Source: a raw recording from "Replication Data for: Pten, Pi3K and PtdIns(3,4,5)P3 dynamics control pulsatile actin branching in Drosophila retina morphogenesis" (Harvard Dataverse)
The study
The authors film living Drosophila retinas, probably pupal (exact age not recorded), by confocal microscopy. They compare wild-type eyes with eyes in which Pten, Pi3K or Rac genes are altered, using reporters of junctions, F-actin, myosin II, Abi, PIP3, Rac1, Pi3K and Pten. Pi3K makes the membrane lipid PIP3; Pten removes it.

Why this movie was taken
It is one of three listed wild-type recordings of GFP-tagged Rac1, alongside three from pten3 mutant eyes. Grey is Rac1-GFP, in a single face-on panel. In general, each ommatidium shows four cone cells inside two primary pigment cells, surrounded by lattice cells and bristles; nothing is labelled here. There are 67 frames about 60 s apart, 0 to 66 min, with no recorded stimulus. The scale is given as 0.106 µm per pixel, but the images were downscaled and there is no scale bar. Stacks were z-aligned, Gaussian-smoothed and projected, so depth and fine detail are lost. The eye is curved and the slab thin: dark edges, changes in visible area or fading can reflect focus drift or bleaching, and sudden whole-field jumps are probably movement. Brightness cannot be compared between movies.

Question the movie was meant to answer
How is Rac1-GFP distributed in the wild-type retina, and does this change over about an hour?

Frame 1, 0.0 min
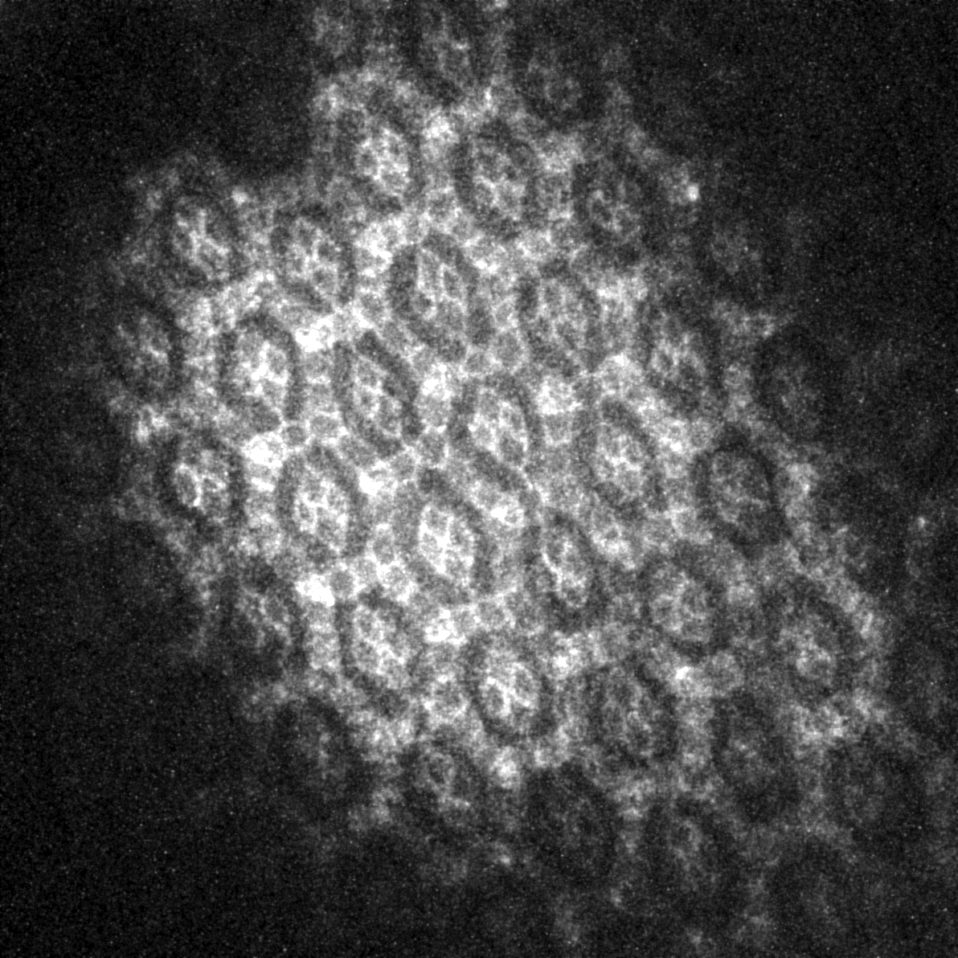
This is a living Drosophila retinal epithelium, in which each ommatidium is a small team of cells: four cone cells wrapped by two primary pigment cells and embedded in a shared lattice of pigment cells and bristle groups. Rac1 is a small GTPase that, when GTP-bound, drives branched actin assembly through the SCAR/WAVE complex (which includes Abi) and Arp2/3. In other work, PIP3 helps recruit the exchange factors that activate Rac, which is why Pi3K and Pten matter here. In such epithelia, protrusive actin is thought to counter myosin II contraction as cell contacts lengthen and shorten. This unperturbed eye provides the baseline. Rac1-GFP reports where the protein is, not whether it is active.

At the start, Rac1 differs by cell type. Cone cells concentrate it along their mutual contacts, forming bright branched figures at ommatidial centres. The primary pigment cells around them hold much less at this level, so they appear as dark oval collars. Lattice cells carry abundant Rac1, both as a diffuse pool and at their borders, with especially bright patches between ommatidia that may be bristle groups or Rac1-rich lattice cells. The dim margins probably reflect the eye's curvature rather than lower Rac1. One frame cannot show whether these patterns fluctuate.

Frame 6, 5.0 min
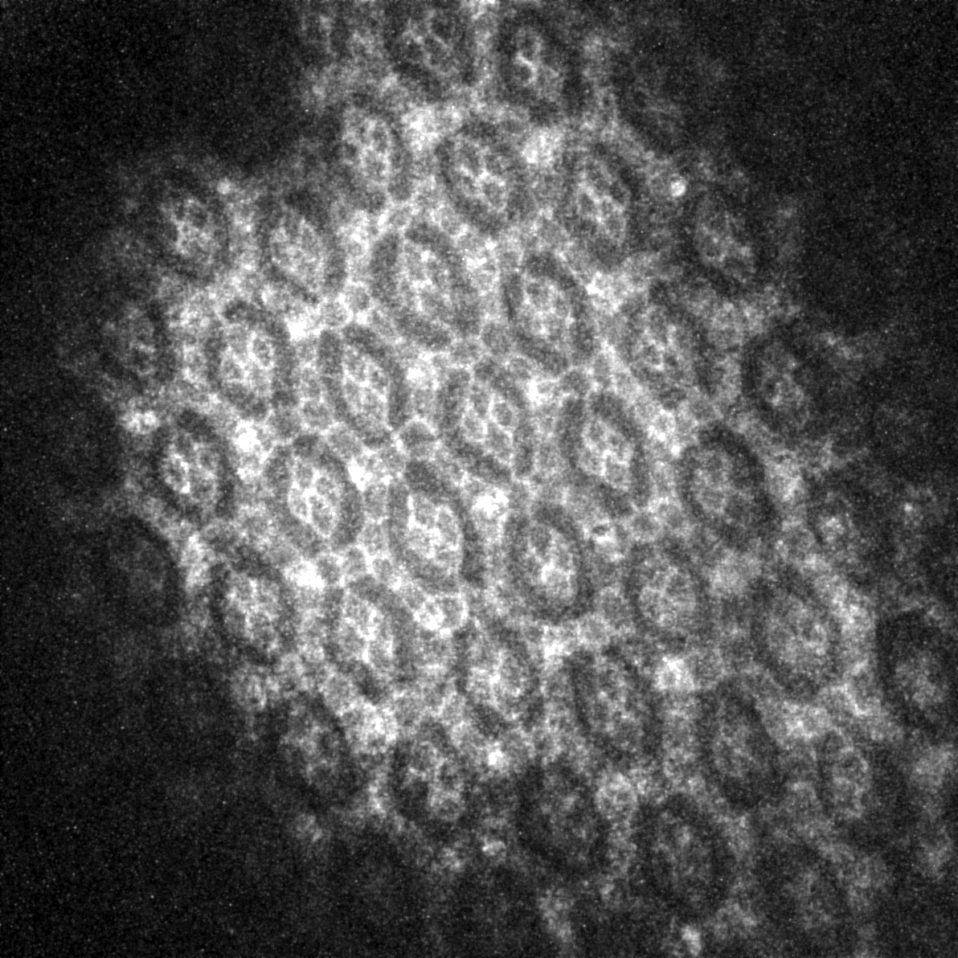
Rac1 keeps the same division between cell types over these five minutes: high along cone-cell contacts, low in the primary pigment cells, and abundant in the lattice. Protein may still be exchanging rapidly within each pool, but the amounts appear balanced enough to preserve the pattern.

The brightest Rac1 patches stay at the same positions between the same ommatidia, though their outlines vary from minute to minute. Those positions are regular: most lie at every second corner of the lattice, while the corners between them are duller. Bristle groups take alternate corners in the pupal eye (PMC2737617), so the patches are probably bristle groups rather than brief bursts of recruitment at random contacts, although no marker proves it. Cone-cell contacts and lattice borders also flicker in sharpness, without a sustained gain, loss or neighbour exchange that I can follow. Real Rac1 turnover could contribute, but so could small changes in focal depth.

Ommatidia at the margins now show the same dark collars and brighter cores as central ones, which supports eye curvature, not a Rac1-poor zone, as the reason for their earlier dimness.

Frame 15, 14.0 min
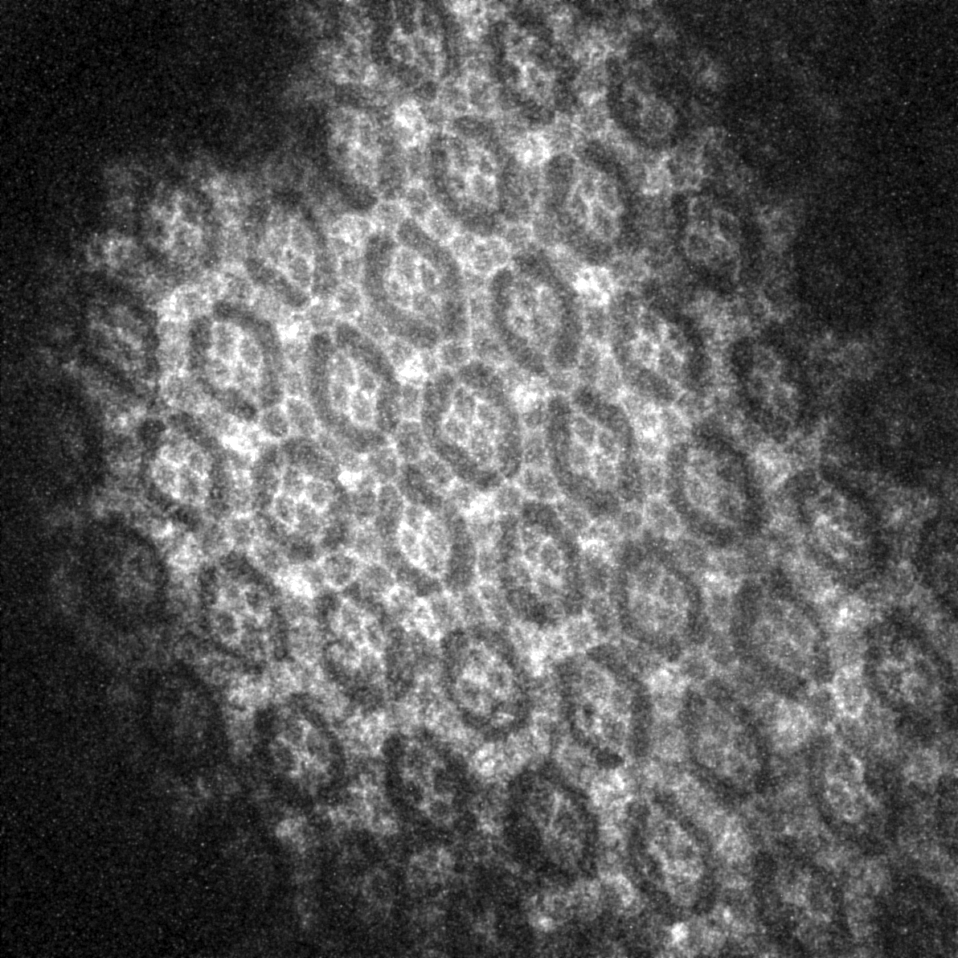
The wild-type retina keeps Rac1 in the same cell-type pattern through 14 minutes, so whatever exchange occurs within each cell is not shifting protein between cell types in any lasting way. Cone cells remain enriched along their mutual contacts and primary pigment cells stay low. The Rac1-rich patches recur beside the same ommatidia, although several brighten, shrink or blur between minutes.

Some patches resolve at times into a bright rim around a duller centre, as expected if Rac1 gathers at the periphery of a small cell. They still occupy the same alternate lattice corners, now more clearly separated from the duller corners between them, which strengthens the bristle-group reading. Lattice borders and cone contacts sharpen and soften without one direction, and probably combine real contact remodelling with focus changes.

Ommatidia along the lower margin now show clearer cone-cell cores and collars. With the whole tissue shifting slightly, this is better explained by their entering the imaged slab than by recruiting Rac1.

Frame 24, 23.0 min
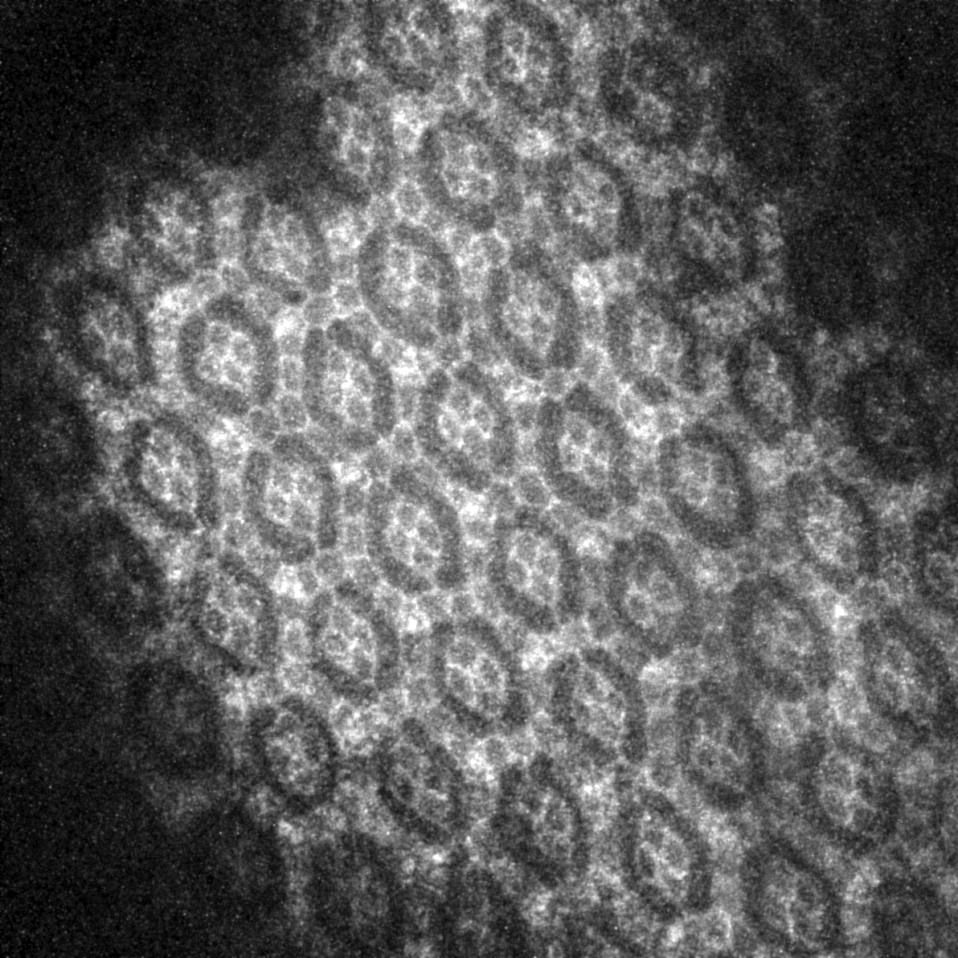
Rac1 stays in balance within each cell type rather than building up or draining away. Through 23 minutes the cone cells still concentrate it along their mutual contacts, the primary pigment cells remain poor in it, and the lattice stays rich, with no neighbour exchange I can follow. Several lattice cells show brighter borders around a diffuse interior. That fits what is known of Rac1 elsewhere: a lipid anchor holds some at the membrane, while RhoGDI keeps another pool soluble, so cells can redistribute Rac1 without making more.

One Rac1-rich patch near the lower margin looks prominent from about 16 to 20 minutes and weaker by 22 to 23 minutes, but relative to its surroundings it dims by only about a tenth. It sits at one of the alternate corners expected of a bristle group and is strong before, during and after that spell. A pulse of recruitment is therefore unlikely; neighbouring ommatidia change in clarity too, so a slight shift in depth is enough. Clearer four-cell cone clusters in some ommatidia need the same caution.

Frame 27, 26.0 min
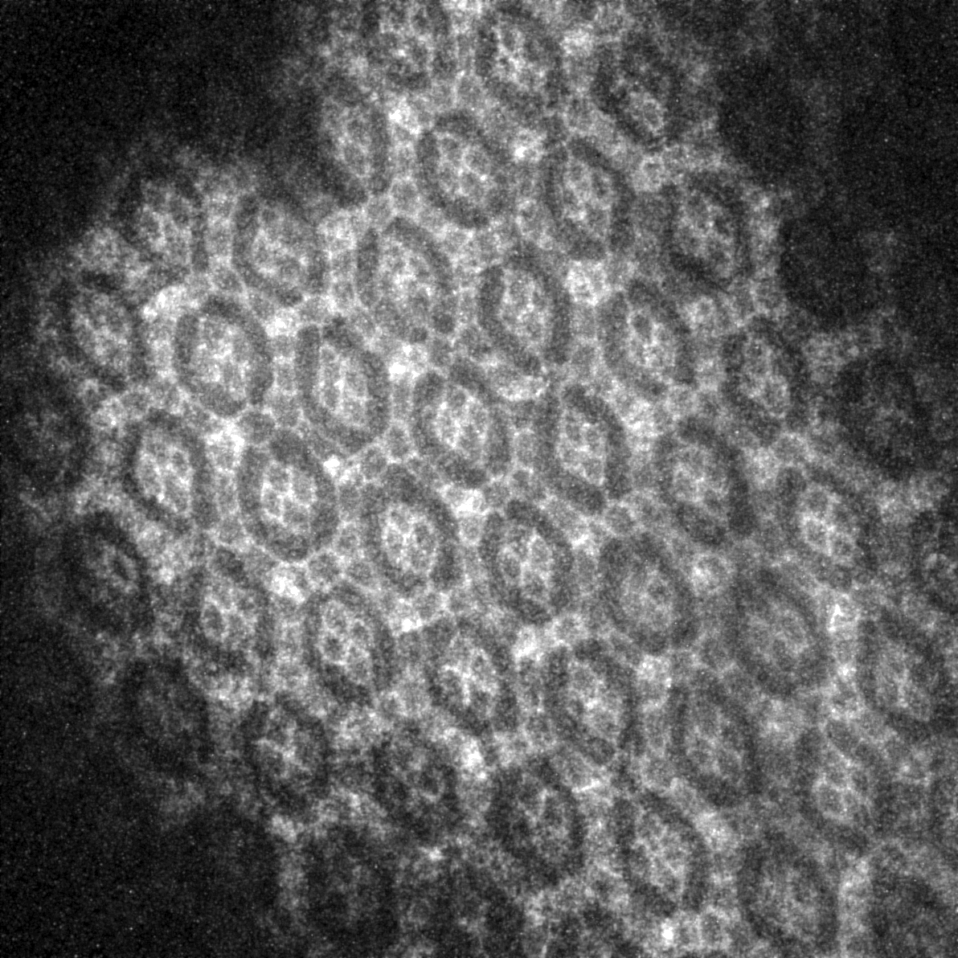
Rac1 keeps its cell-type pattern through 26 minutes, and one local change in the lattice is worth weighing. A Rac1-rich patch between three ommatidia passes from a broad, mottled area at 23 minutes to a small bright focus by 25 to 26 minutes, while the lattice cells around it stay recognisable. The patch holds one of the alternate corners where bristle groups belong, so the cells involved are probably a bristle group. They may be narrowing their apical surface, or clustering Rac1 at one contact. However, the peak stands out from its surroundings only a few per cent more than before, and other patches are at times just as compact, so a shift in depth that reveals a narrower level of the same cells is at least as likely. Without a myosin or F-actin marker I cannot separate these.

Cone-cell contacts look sharper in several ommatidia toward one side of the eye, and a marginal ommatidium's core becomes visible there, while some on the opposite side blur. That opposed change suggests a slight tilt of the tissue rather than Rac1 recruitment by cone cells.

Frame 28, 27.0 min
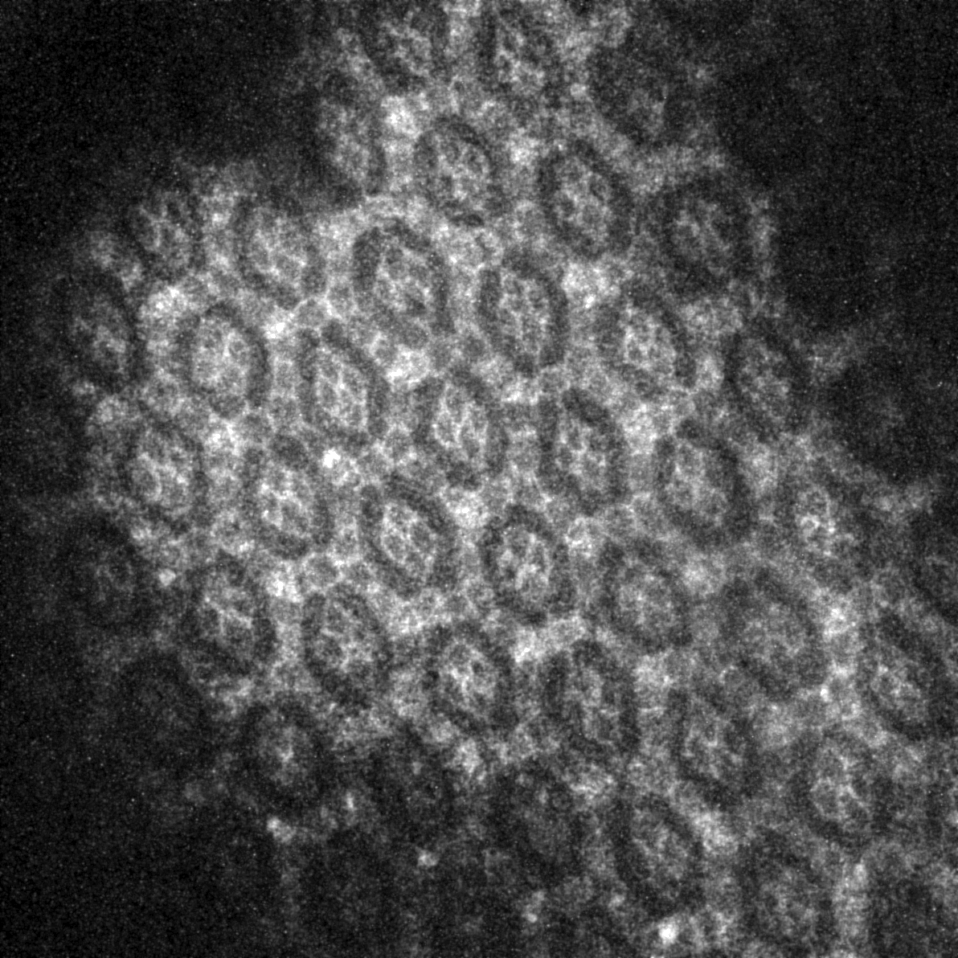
The retina shows no lasting redistribution of Rac1 in this minute; the epithelium has mostly moved relative to the imaged slab. Signal falls at once by about a tenth at the centre, by a fifth to a third at the upper and side margins, and by more than a third along the lower margin, while cone cells and lattice keep their arrangement and Rac1 pattern. On a domed eye, loss on several sides at once fits a slightly more apical section better than Rac1 leaving the marginal cells.

That shift is informative: where the lower lattice dims, a few compact Rac1-rich foci between ommatidia remain visible. They probably lie at or above the apical surface, as projecting bristle structures would, which strengthens the bristle-group reading. The tight focus at the bristle corner seen at 26 minutes is now at its brightest, about a tenth above its earlier level relative to its surroundings. An apical section could do that by itself, so constriction or clustering remains unproven. A sharp, Rac1-rich line in the lower lattice becomes diffuse, and may simply have left focus.

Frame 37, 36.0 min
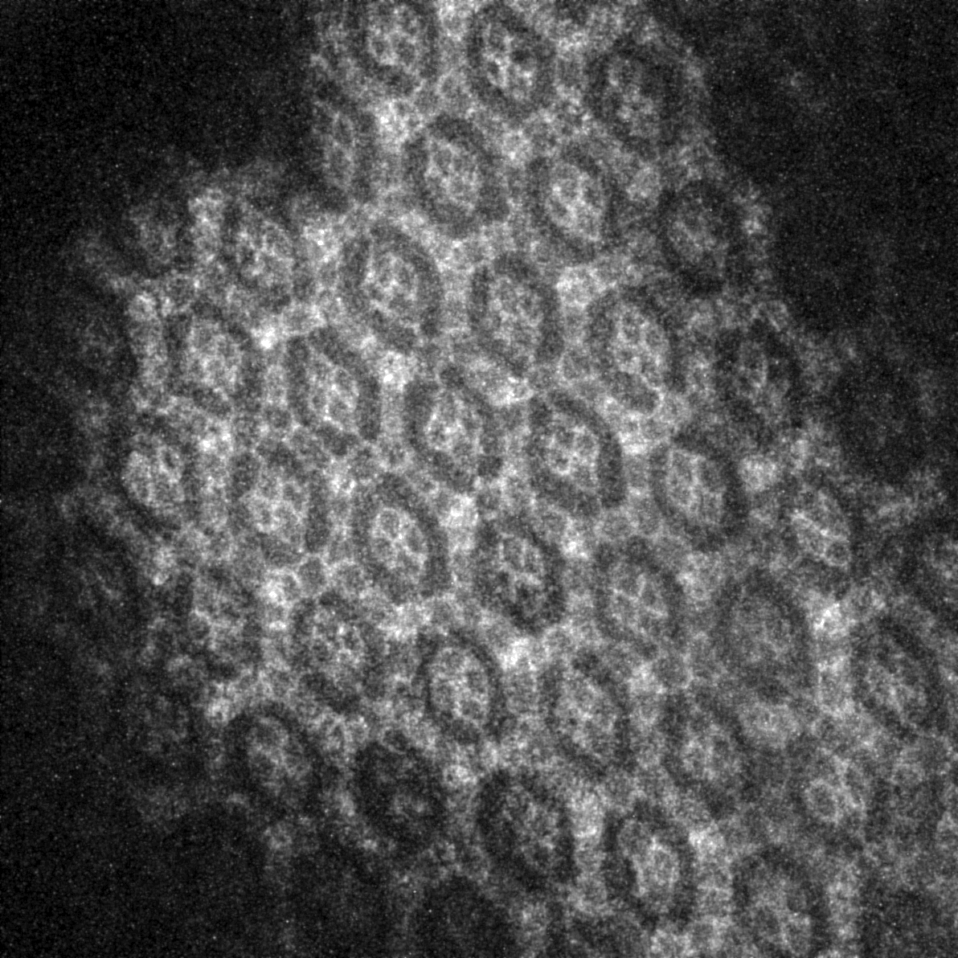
The lattice slowly remodels while Rac1 keeps its cell-type pattern. Averaging over several minutes shows that at one dull corner, two lattice cells that had stood side by side, both reaching the same end of the corner, have become stacked: one now spans that end alone, with the other beyond it. This looks like a shift in cell contacts, spread over roughly the last fifteen minutes, although I cannot confirm a complete neighbour exchange.

The tight focus at the bristle corner does not last. It is gone by 28 minutes, leaving a broader, mottled, Rac1-rich area between the same three ommatidia, so lasting constriction is unlikely. The compact foci in the lower lattice also disappear by 30 minutes, while that margin is still at its dimmest; its collars and cone-cell cores clear only from about 33 minutes. The section may be moving back a little deeper there, but the overall dimming of 27 minutes has not reversed.

Other Rac1-rich corners persist beside the same ommatidia, and cone cells remain enriched along their contacts. Lattice cells show a few sharp, linear accumulations around 33 minutes, too brief to distinguish recruitment from focus. One flank fades while the opposite and lower margins hold or clear, favouring tissue tilt over Rac1 redistribution.

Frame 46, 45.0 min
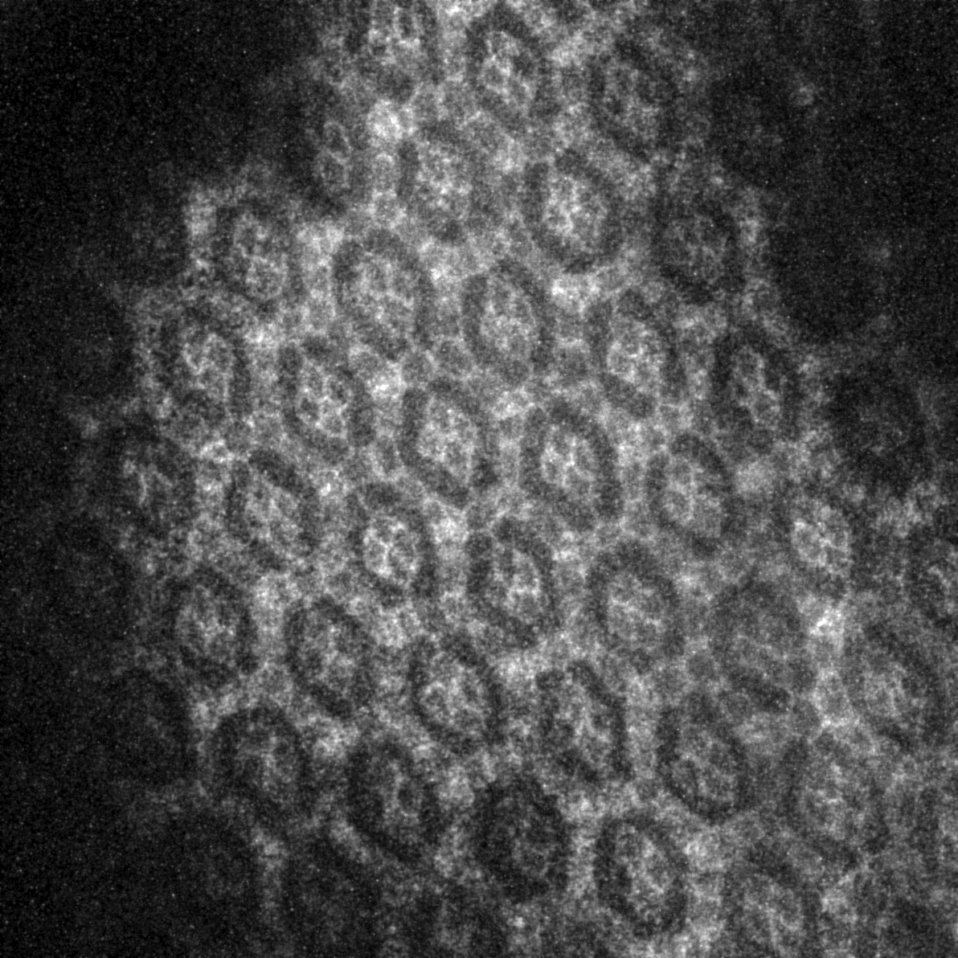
The lattice continues to hold Rac1 unevenly among its cells, and that unevenness is stable for another nine minutes and strikingly regular. Rac1-rich patches occupy almost every second corner around the ommatidia, while the corners between them hold duller cells with Rac1 along their borders. In the known lattice, bristle groups and tertiary pigment cells alternate at corners in just this way (PMC2737617), so the patches are very probably bristle groups and the dull corners tertiary niches, though no marker confirms it. Several dull corners still hold two or three small cells. In other work such niches often contain three cells around 24 h of pupal life before one remains (PMC2737617), so this lattice is probably still being refined. One patch looks like a rounded, mottled cell around 40 to 44 minutes, then blurs, without a lasting change in Rac1.

Cone cells keep Rac1 along their mutual contacts; the four-cell outlines sharpen around 40 minutes in some ommatidia and soften again, with no exchange of contacts that I can follow. One flank keeps fading while the opposite one holds its signal, better explained by the eye tilting through the slab than by Rac1 leaving those cells.

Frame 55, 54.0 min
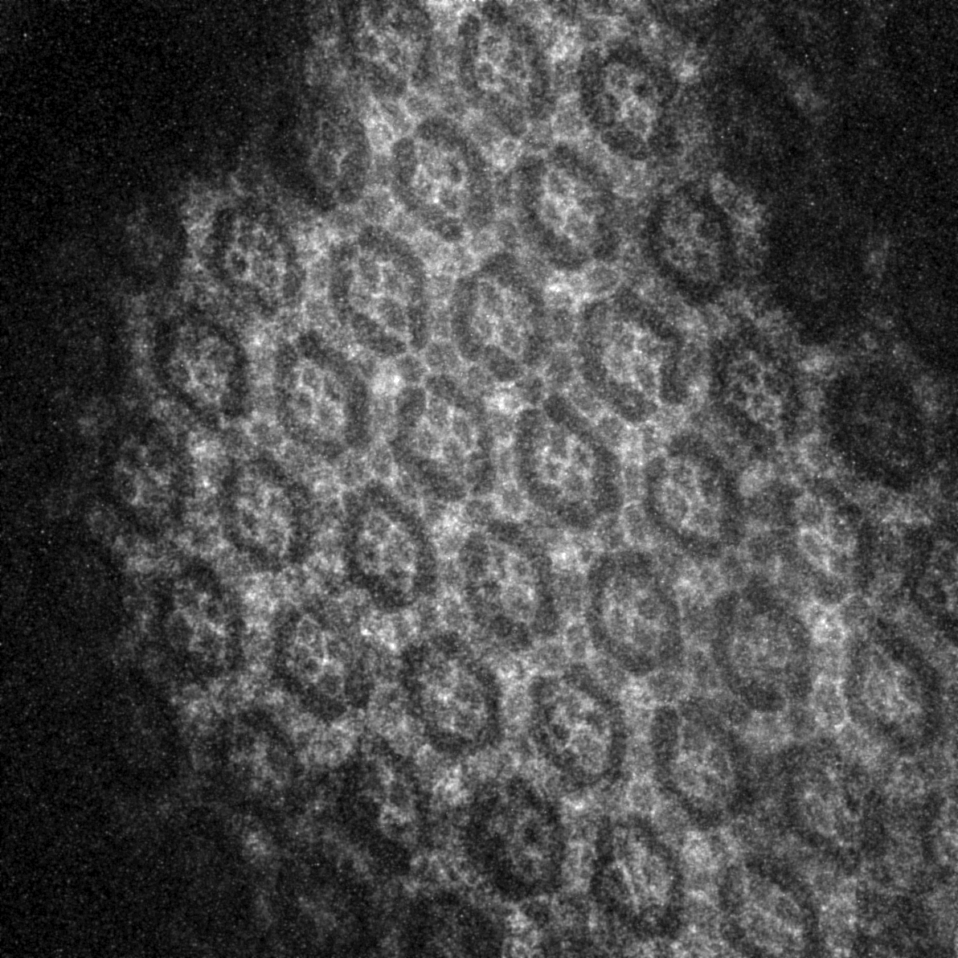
Wild-type cells still hold Rac1 in the same cell-type pattern at 54 minutes. Cone-cell contacts sharpen and soften from minute to minute: in one ommatidium toward the lower flank the four cone cells are sharply outlined at 45 minutes, less distinct by 50, clear again at 52 and softer at 54, when a neighbour's branched contacts stand out instead. These changes say little about Rac1. In central ommatidia the contact signal varies by only about a tenth, no more than image noise would give, and neighbours are unrelated, as chance would make them. Variation is larger and lasts beyond a minute mainly in marginal ommatidia, where the tissue moves in and out of the slab. I can follow no cone-cell rearrangement, and none need be expected in an hour, since cone cells take about 10 h to exchange neighbours in other work (PMC8180261).

The tissue itself is slowly spreading: ommatidia now lie nearly 3% farther apart along both axes than at the start. Apical growth would do this, although a change in tilt on the curved eye could contribute.

The lattice keeps its Rac1-rich corners beside the same ommatidia, with duller, outlined cells at the corners between. Lower marginal ommatidia dim around 50 to 52 minutes and partly recover, which points to movement through the slab rather than Rac1 loss.

